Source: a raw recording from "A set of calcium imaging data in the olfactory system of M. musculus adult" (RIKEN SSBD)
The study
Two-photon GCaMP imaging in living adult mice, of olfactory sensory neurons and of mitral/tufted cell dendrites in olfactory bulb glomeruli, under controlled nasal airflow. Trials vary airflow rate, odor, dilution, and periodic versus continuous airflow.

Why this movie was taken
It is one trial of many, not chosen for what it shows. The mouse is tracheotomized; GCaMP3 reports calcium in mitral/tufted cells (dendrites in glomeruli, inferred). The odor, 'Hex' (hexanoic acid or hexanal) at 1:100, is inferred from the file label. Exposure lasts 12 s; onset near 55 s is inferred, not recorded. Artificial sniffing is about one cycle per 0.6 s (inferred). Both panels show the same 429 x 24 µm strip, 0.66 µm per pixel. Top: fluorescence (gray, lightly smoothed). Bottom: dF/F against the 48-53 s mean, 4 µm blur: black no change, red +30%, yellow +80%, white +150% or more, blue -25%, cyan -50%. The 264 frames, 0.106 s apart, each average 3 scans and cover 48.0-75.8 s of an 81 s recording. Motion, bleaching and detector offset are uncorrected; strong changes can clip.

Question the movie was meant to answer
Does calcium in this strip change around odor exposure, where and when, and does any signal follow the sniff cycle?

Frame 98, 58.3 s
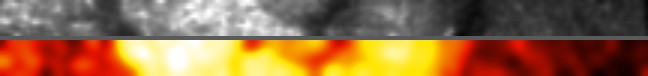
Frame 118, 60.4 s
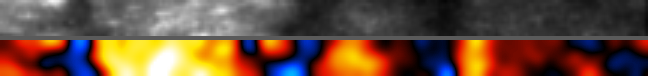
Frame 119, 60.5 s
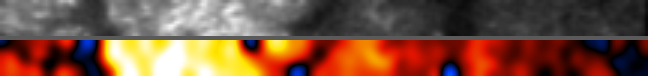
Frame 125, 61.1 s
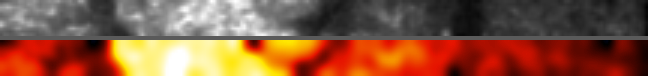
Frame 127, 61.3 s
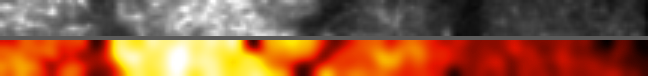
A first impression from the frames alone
One glomerular tuft is suppressed during odor and rebounds strongly for more than 8 s after the inferred offset, while its neighbour does the reverse. Seen: this tuft loads to at least +150% at 55-56 s and declines to average peaks of about +45-50%. It falls almost to baseline near 67.6 s, then climbs to averages of +130-140% at 69-72 s and still pulses at about +90-100% near 75 s. The neighbour keeps strong pulses to 66.6 s and then collapses. The rebound occurs between unmoved gaps, so displacement does not explain it, and recovery this large excludes bleaching or irreversible loss. Established: receptor channels differ in sensitivity, and depolarization block at high concentration has been proposed for sensory neurons [PMC6045664]. In mouse glomeruli, suppressed mitral/tufted calcium usually accompanies reduced glutamate signal [PMC8059884]. Inference: a very sensitive channel may be overdriven at 1:100 and respond best to the falling residue, so the pattern of active glomeruli would partly invert at offset. Interglomerular or presynaptic inhibition that lifts at offset is the main alternative.

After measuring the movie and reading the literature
Glomerulus fades during odor, surges again afterwards
In one trial in one mouse, one of five measured patches of olfactory bulb tissue responded strongly to an odor, faded to roughly a quarter of that level while still pulsing with the sniffs, and pulsed strongly again for more than 8 seconds after the odor apparently stopped, while its neighbour switched off.

What cannot be settled comes first: no repeat trial, lower dilution, odor-detector trace, axon signal or drug test is available, so the cause is untested and the count is 1 of 5 regions, 1 event, 1 animal.

What is seen is solid. Tuft B and its bright neighbour A load together near 55 s. B's slow calcium level then falls with a time constant near 2 s, from at least +146% to +40-47%, while A drifts from +132% to +95%. B never drops below rest, so 'sag' is better than 'suppression'. Its sniff pulses also weaken, from about 0.43 to mostly 0.18-0.27 in mid odor, but do not vanish, and they recover to 0.32-0.41 from 64.5 s, before the inferred offset. That early recovery, while A, A2 and L decline, was missing from the first reading.

At offset A gives its last full pulse at 66.6 s and collapses. B skips one cycle, touches +9% at 67.56 s, then climbs over three sniffs. Thirteen of 13 later cycles peak above all 4 late-odor cycles, and 11 of 13 are larger trough to peak. The surge averages +116% at 70-71 s and decays with a time constant near 10 s.

Could imaging or processing make this? Averaging 3 scans and projecting to a fixed-scale dF/F cannot create a one-tuft surge visible in the gray panel; clipping only hides the onset's true height, and the excerpt stops before B returns to rest. The tissue moves 3-4 pixels across the offset window and its structure never fully regains the pre-odor state, so a small focus change is possible, but L and R do not surge and the two response maps correlate 0.90.

The surge is sniff-locked at about 12 times B's pre-odor pulse, so a purely internal rebound is not enough: inhaled drive must remain (inference). Residual odor is likeliest, but only A, 1 of 4 other regions, keeps clearly raised pulses; L and R speak against a general residue, and A2 may be spill. Release of inhibition or recovery from adaptation (45%) and sensory overdrive (30%) both fit the sag and early recovery. The skipped cycle counts against simple overdrive. One-cycle transients in L and R at 67.4 s leave a delivery effect open (18%).

The nearest paper opened, PMC13066794, reports anticorrelated, long-lasting OFF patterns in mouse mitral/tufted glomeruli; glomerular OFF responses go back to PMC3578271. Left as new is the sniff-resolved ON-sag-OFF sequence in a strong responder. The source paper could not be read and may plot this trial.

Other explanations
1. Release of inter- or intraglomerular inhibition, or recovery from adaptation, about 45%. For: sag while neighbours are active, recovery as they fall (B begins to regain from 64.5 s while A, A2 and L decline), published OFF patterns attributed to released inhibition (PMC13066794). Against: pulses persist through the sag, and a tonic rebound alone would not be sniff-locked.

2. Sensory overdrive with best response to the falling residue, about 30%. Evidence in best_explanation.

3. Delivery effect (second odor, contaminant or flow step at the switch), about 18%. For: one-cycle transients in R (+0.19) and L (+0.20) at 67.34-67.45 s, a skipped B cycle, no stimulus log. Against: no sustained surge in the 4 other regions; would have to be selective for B.

4. Motion, focus or display, about 4%. For: a 3-4 px relaxation across the offset window, and structure that does not fully return to its pre-odor state (best-shift correlation L 0.99 within baseline to 0.86, R 0.985 to 0.92), so a small plane change is possible. Against: L and R are registered as well yet show no surge; structure in L had already changed at 56-59 s (0.906); maps match 0.90.

5. An overlapping second unit producing the surge, about 3%. Against: same outline and internal map.

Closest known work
Nearest: PMC13066794 (opened, passages). Two-photon GCaMP6f of mouse mitral/tufted glomeruli: ON and OFF patterns anticorrelated, OFF activity lasting seconds, rebound after suppression mentioned, release of inhibition proposed. Same: partial inversion of active glomeruli at offset. Different, and what is left as new: one strong ON responder (of 5 regions here) that sags and then returns as an OFF responder, resolved sniff by sniff under artificial sniffing; the passages I read do not show this.

PMC3578271 (opened, passages): OFF responses in 3% of responding juxtaglomerular cells and 2% of glomerular regions; rebound in odor-inhibited cells. Different: pure OFF or inhibited, not ON-sag-OFF.

PMC11908152 (opened, passages): nearly half of M/T glomeruli rise then fall with concentration, linked to sensitivity, explained by inhibition. Passages found do not treat offset.

PMC6397952 (opened, passages): M/T cells selective for concentration decrements; spikes, single-sniff steps.

PMC8059884 (opened, passages): suppressed M/T calcium nearly always accompanied by reduced glutamate. Offset surges not found in the passages.

PMC6045664 (opened, passages): proposes depolarization-induced sodium channel inactivation in sensory neurons at high concentration; glomerular recovery at offset not found.

PMC8474650 (opened, passages): bulb output adapts while sensory input stays stable.

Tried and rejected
- Needed and not runnable: repeat trial, lower dilutions, detector or valve log, axon or glutamate imaging, drugs.
- Lateral motion as the cause: two events, neither at the surge; a 3-4 px relaxation does cross the offset window.
- Focus change: tested by structure correlation; not fully excluded, but L and R do not surge.
- Clipping: the dF panel clips early, so B's onset was re-estimated from gray, which is itself 1.8% saturated at frame 74. Early pulse size in B may be compressed by indicator or display saturation.
- Spill from B as source of A's residual pulses: rejected for A, not for A2.
- Pre-odor pulses as neural airflow drive: not established. L, A, A2 and R share one phase (about -103 to -119 degrees), as common movement could give; B differs (-60).
- True suppression below rest: not seen; B's troughs stay at +0.25 at 64-65 s.
- My earlier claim that B's pulses did not shrink during odor: withdrawn.
- Phase differences between A and B: about one third to two thirds of a frame, not used.
- A check script failed and was rerun as; a check text was cut and redone in a check.
- All ten searches used (4, 6, 7, 8, 11, 14, 16, 22, 23, 25).

